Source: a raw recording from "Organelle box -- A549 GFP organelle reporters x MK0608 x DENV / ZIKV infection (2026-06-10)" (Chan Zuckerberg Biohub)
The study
Live A549 human lung adenocarcinoma cells carry one GFP organelle marker and one mCherry virus reporter. Wells combine MK-0608 (a chemical inhibitor of viral genome replication) or its solvent DMSO with no infection or infection by the virus matching the reporter (dengue or Zika).

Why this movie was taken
It is one field of nine from the uninfected, 30 µM MK-0608 condition (well 05), a control without virus; nobody chose it for what it shows. Top left: GFP-SEC61B, an endoplasmic reticulum marker. Top right: label-free phase, one plane. Bottom left: mCherry pAL17, a Zika translocation sensor; from general knowledge, such sensors are anchored in the endoplasmic reticulum and enter the nucleus once cut by the viral protease. Bottom right: merge, GFP green, mCherry magenta. Spinning-disk confocal, 0.352 µm per pixel; only 4 frames, at 0, 6, 12 and 18 h after the first, so events between frames are unseen. GFP is a maximum projection that may not span the cells' depth; how mCherry was projected is not stated. Fluorescence has fixed contrast, gamma 0.7, and bright parts may saturate. Bleaching, drift and focus are uncorrected.

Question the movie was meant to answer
Without virus but with MK-0608, what do the cells, the endoplasmic reticulum marker and the sensor look like, and do they change over 18 h?

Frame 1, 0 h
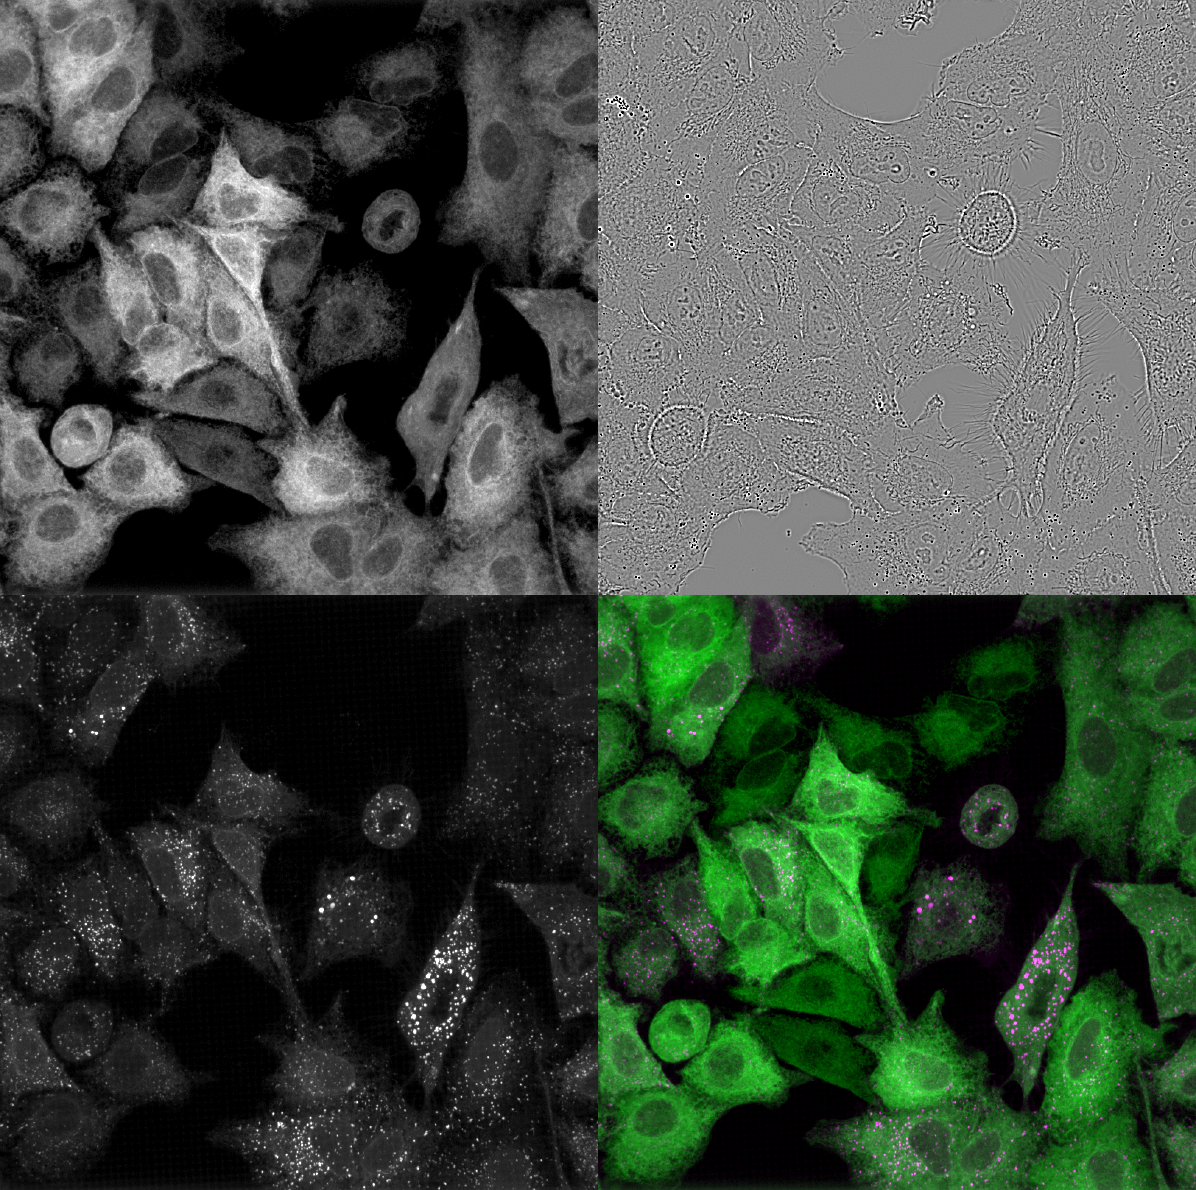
These A549 lung carcinoma cells carry two reporters on the same membrane system. GFP-SEC61B, a tail-anchored subunit of the Sec61 translocon, labels the endoplasmic reticulum, including the nuclear envelope. The mCherry sensor should stay tethered to the reticulum until Zika protease cuts it and its fragment enters the nucleus. MK-0608 is a nucleoside analogue that blocks the viral polymerase; with no virus present, this well tests whether the drug or time alone alters the cells or sensor.

At the start the cells look mostly healthy, spread in a patchy monolayer with cell-free gaps. Their reticulum is dense around the nucleus and opens into a lacy network toward the edges, with rims marking intact nuclear envelopes. GFP brightness varies severalfold between neighbours, probably reflecting unequal expression. The sensor gives a faint haze plus puncta; nuclei carry a haze about as bright as the cytoplasm, but none stands out as filled, as expected without protease. A group of GFP-dim cells already shows almost no sensor. Puncta are largest and brightest in one spindle-shaped cell; they may be sensor aggregates or lysosomes holding degraded sensor, which these markers cannot separate.

The culture is dividing. A rounded cell still tethered by retraction fibres excludes both reporters from a ragged central zone, as in mitosis, where the spindle and chromosomes sit in a region free of GFP-Sec61β membranes (PMC9066052). The spindle-shaped cell, also fringed by retraction fibres, and a broad cell at the right edge have similar zones without an envelope rim, so they are probably mitotic too. A second rounded cell at lower left is less clear.

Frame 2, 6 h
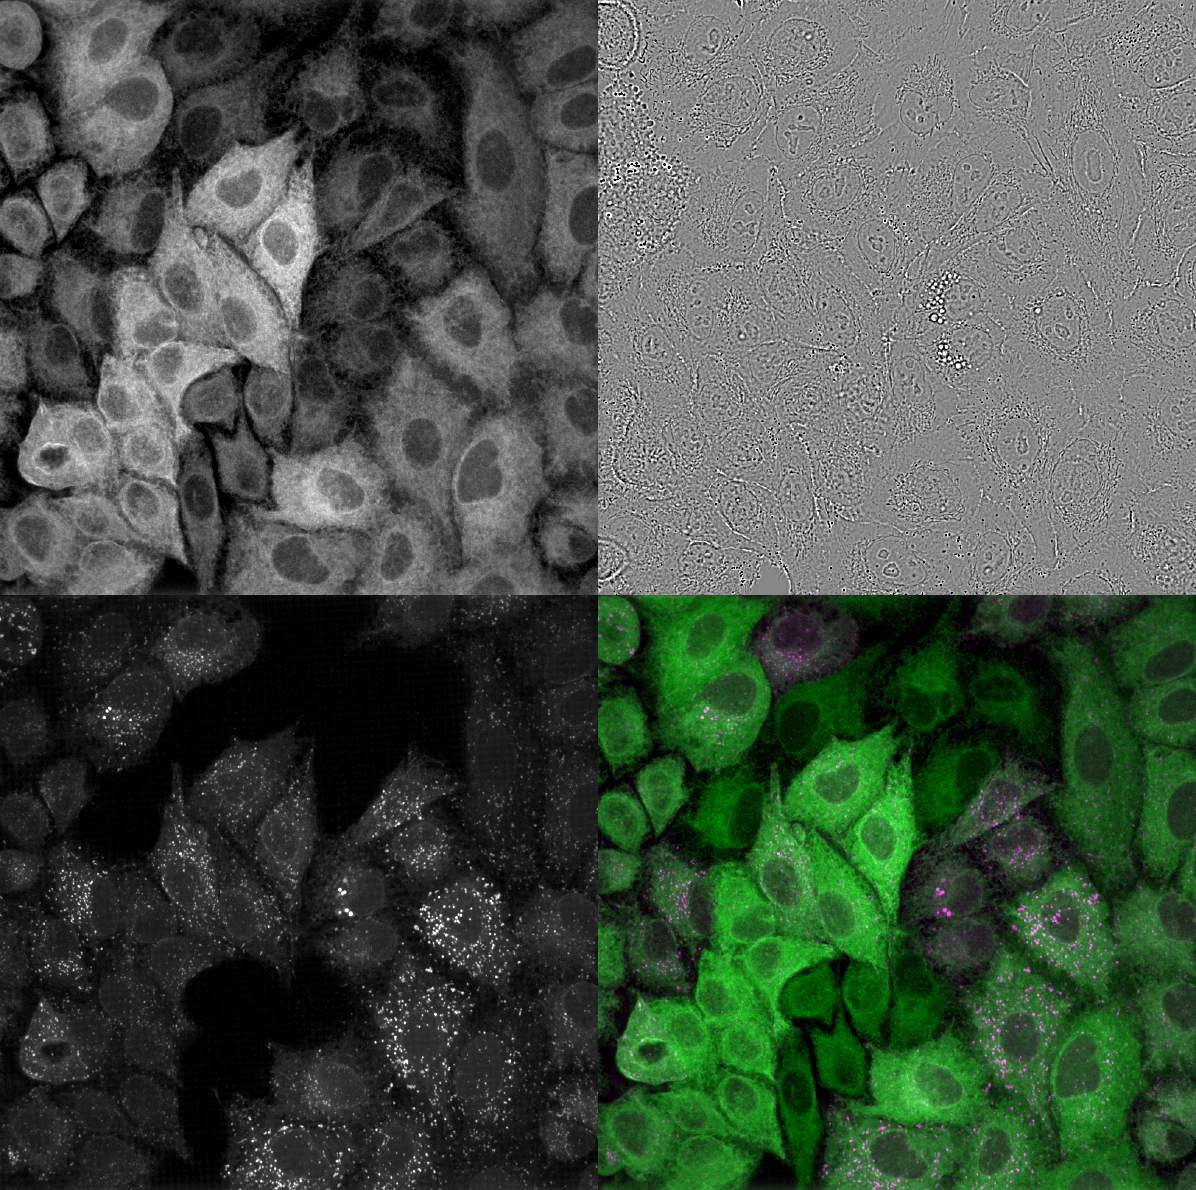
The cells keep dividing and spreading in 30 µM MK-0608, so the drug has not stopped growth over these 6 h. More, and often smaller, cells now occupy the field, and their reticulum reaches across most of the former gaps: area without GFP falls from about 20% to 2%. The rounded cell with retraction fibres is gone; two puncta-bearing cells with interphase nuclei lie near its place, probably its daughters. The two GFP-dim cells below the bright cluster are probably now four. The spindle-shaped cell, probably mitotic at 0 h, is also gone, and two spread cells of similar GFP level, both filled with bright sensor puncta, lie at its place; they are probably its daughters, with the puncta shared nearly equally, though 6 h gaps prevent tracing.

The reticulum remains lacy, with intact envelopes in most cells. One cell at lower left excludes both reporters from a ragged zone, possibly mitotic chromosomes.

The sensor stays cytoplasmic and punctate over a faint nuclear haze, and no nucleus fills. The GFP-dim cells still show almost no sensor, probably reflecting unequal expression, and cannot report cleavage. Coarse granules cluster beside the nucleus in two neighbouring cells, where a single cell had only scattered ones at 0 h. Only one of the two has large sensor puncta there, so the granules are not simply sensor deposits. Coarse granular texture also covers the cells at the upper left edge.

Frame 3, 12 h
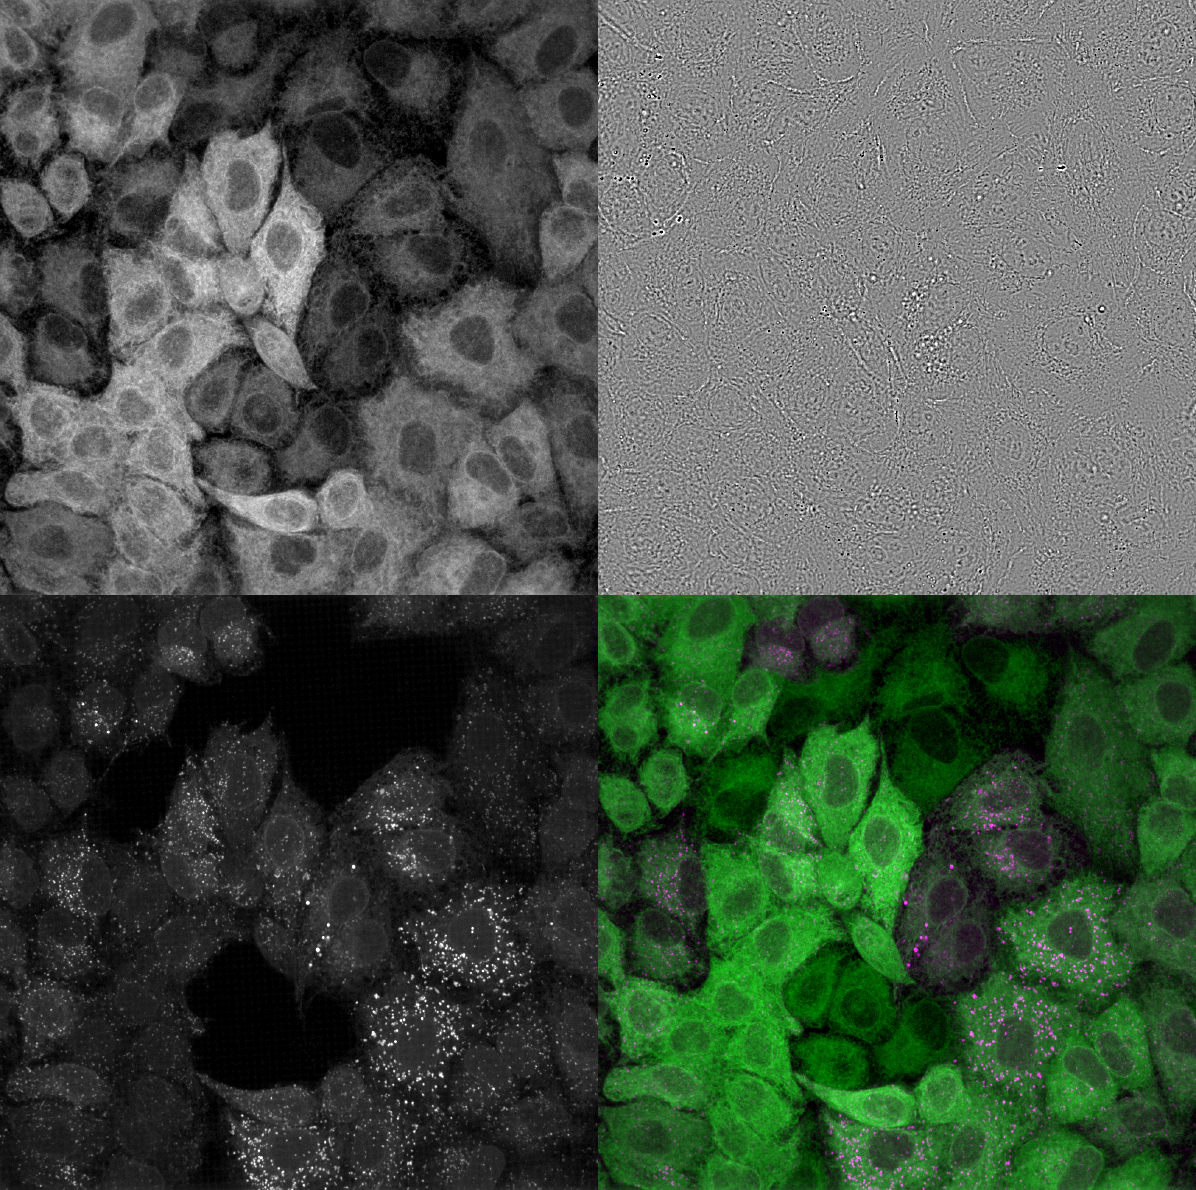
The population keeps dividing in MK-0608, and daughters appear to inherit the sensor puncta along with the reticulum. Where single cells lay at 6 h, smaller neighbouring pairs of matching GFP brightness now sit: one pair below the GFP-dim group, one at lower right in place of a large-nucleus cell. At upper left, two punctate cells have each probably become a pair, with puncta in both members, though in one pair one member holds roughly three times the puncta signal of the other. The divisions themselves fell between frames. The ragged reporter-free zone at lower left is gone, consistent with a completed mitosis but not traceable.

One narrow, sensor-positive cell right of the bright cluster has probably flattened. The reticulum stays lacy, and nuclear envelopes look intact.

No nucleus fills with sensor. The faint nuclear haze is present in most sensor-positive cells, close to the brightness of their cytoplasm, and has not risen since 0 h, so it is a baseline (uncut sensor above and below the nucleus, or a little free mCherry) and not accumulating cleavage product. The coarse granules look looser, but softer phase focus could contribute. The GFP-dim group remains sensor-negative and uninformative about cleavage.

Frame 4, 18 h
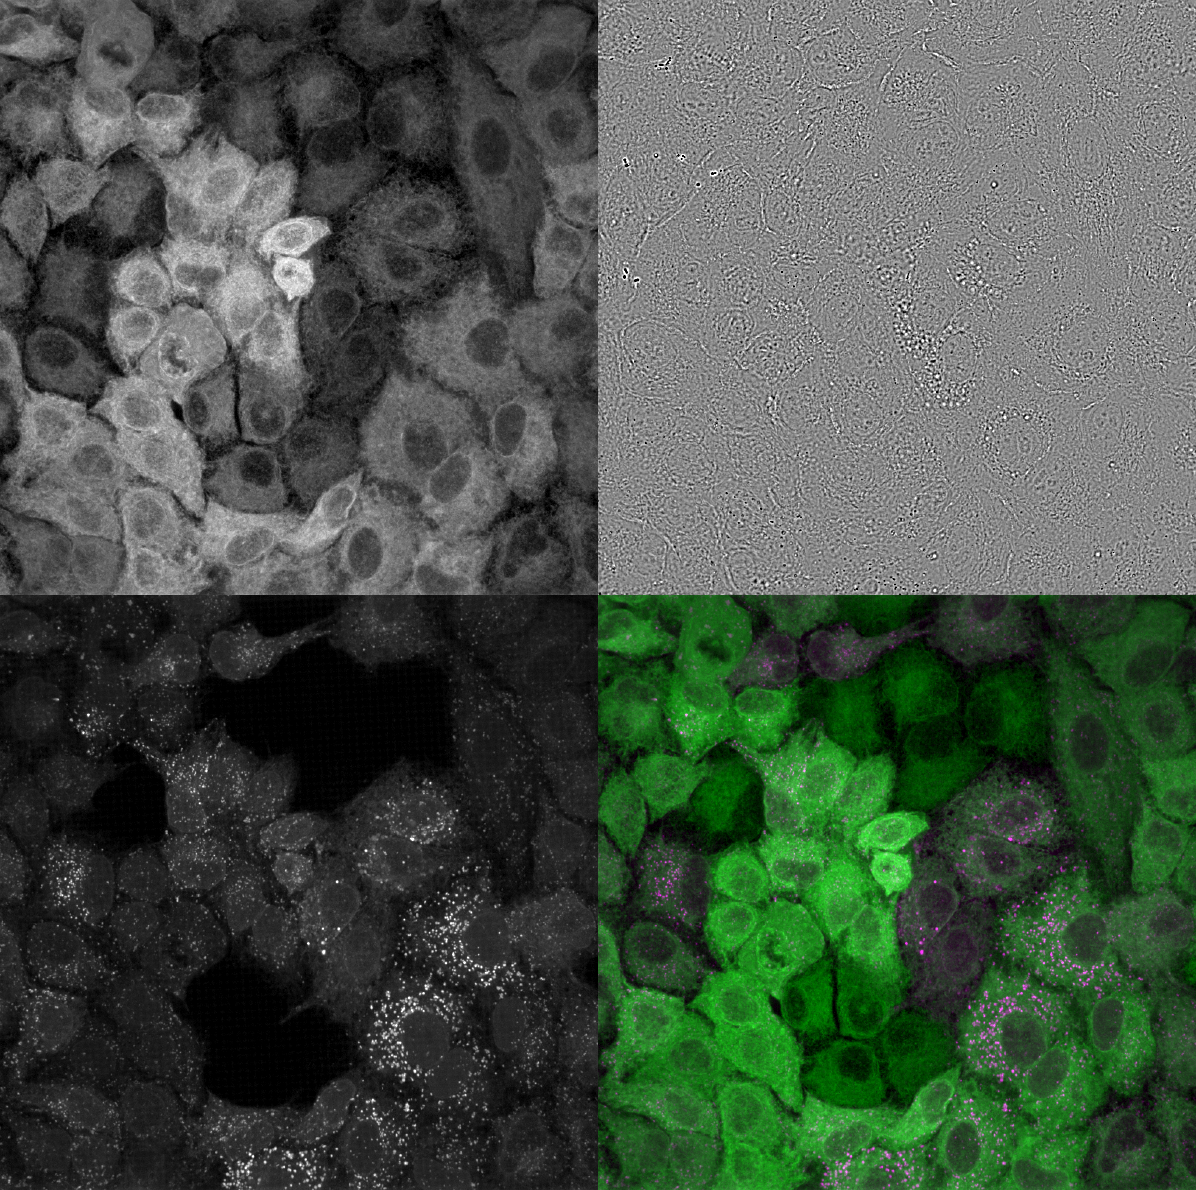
The cells are still entering mitosis after 18 h in MK-0608, so neither the drug nor crowding has stopped the cycle. In the bright cluster, one broad cell excludes GFP-SEC61B from a ragged central zone edged by bright reticulum, probably condensed chromosomes; a cell at upper left looks similar. Small, brightness-matched pairs at the cluster's left and right edges are probably recent daughters. The compact, very bright right-hand pair could instead include a stressed cell. The matching pair at lower right has moved apart and spread.

The reticulum stays dense or lacy, and interphase envelopes look intact. In the two cells richest in sensor, puncta now gather to one side of the nucleus, suggesting intracellular redistribution. Coarse phase granules are more conspicuous and involve more cells, so the earlier loosening was not lasting; vesicles or lipid droplets are possible, and focus may contribute.

Still no nucleus fills with sensor, so this control shows no cleavage-like response at the sampled times.

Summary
These A549 cells carry GFP-SEC61B in the endoplasmic reticulum and a Zika sensor that should stay tethered there until viral protease cuts it. Without virus, the sensor should remain cytoplasmic while ordinary growth continues.

At 0 h the cells form a patchy monolayer with open gaps, and three cells are probably mitotic: one rounded, one spindle-shaped and rich in sensor, one broad at the right edge. By 6 h more cells, many smaller, have spread into nearly all the gaps, and probable daughters lie at the places of the rounded and spindle-shaped cells. At 12 h the layer is closed, and small, brightness-matched pairs suggest further divisions, with sensor puncta in both members of some pairs. At 18 h probable mitoses are still present.

Throughout, the reticulum stays dense near the nucleus and lacy toward the edges, with intact envelopes in most interphase cells. The sensor stays punctate over a faint haze that includes the nuclei from the start and does not rise. Its puncta shift to one side of the nucleus in the two richest cells by 18 h, while GFP-SEC61B there stays evenly spread. Coarse phase granules, scattered in one cell at 0 h, cluster in two cells at its place at 6 h, look looser at 12 h and involve neighbouring cells at 18 h.

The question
Largely answered for this field. In uninfected cells with MK-0608, the cells look largely healthy, the reticulum keeps its normal organization, and no nucleus fills with sensor at 0, 6, 12 or 18 h. In a Zika-infected field without the drug from the same dataset, about 15 nuclei pass a fill threshold at 12 and 18 h that none passes here, so the absence is meaningful for sensor-expressing cells. Sensor-negative cells are uninformative.

Things do change: the cells multiply and crowd (clearest from 0 to 6 h), while granules and puncta redistribute (18 h). Two uninfected DMSO fields also show crowding, sensor puncta and granule-rich cells, so none of these needs the drug; a smaller drug effect would take counts over many fields. Brief events between frames would be missed, and one field limits generality.

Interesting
Large sensor puncta may be shared unevenly at some divisions. A cell with a few large puncta at 0 h is probably replaced by two at 6 h, only one carrying them, and one upper-left pair at 12 h differs about threefold. The probable daughters of the spindle-shaped cell, with many puncta, share them almost equally. Chance sorting of a few stable aggregates or lysosomes would give this pattern. Confidence is low to moderate because the lineages are inferred; imaging every 10 minutes with LysoTracker would test it.

Coarse granules spread locally between 12 and 18 h, to cells beside the first pair and around the nucleus of a sensor-rich cell. The whole field shows no steady increase, because an upper-left granular patch is strongest at 6 h and phase focus varies. They could be lipid droplets or swollen endolysosomes. Stain for neutral lipid and LAMP1, with unilluminated controls.

Sensor-negative cells form neighbouring patches that persist from 0 to 18 h, over roughly 11–14% of the field, and some sensor-positive cells are GFP-dim. Heritable silencing or loss of the sensor is plausible, with moderate confidence. Sort negative cells, test for the transgene and try reactivation with epigenetic inhibitors.

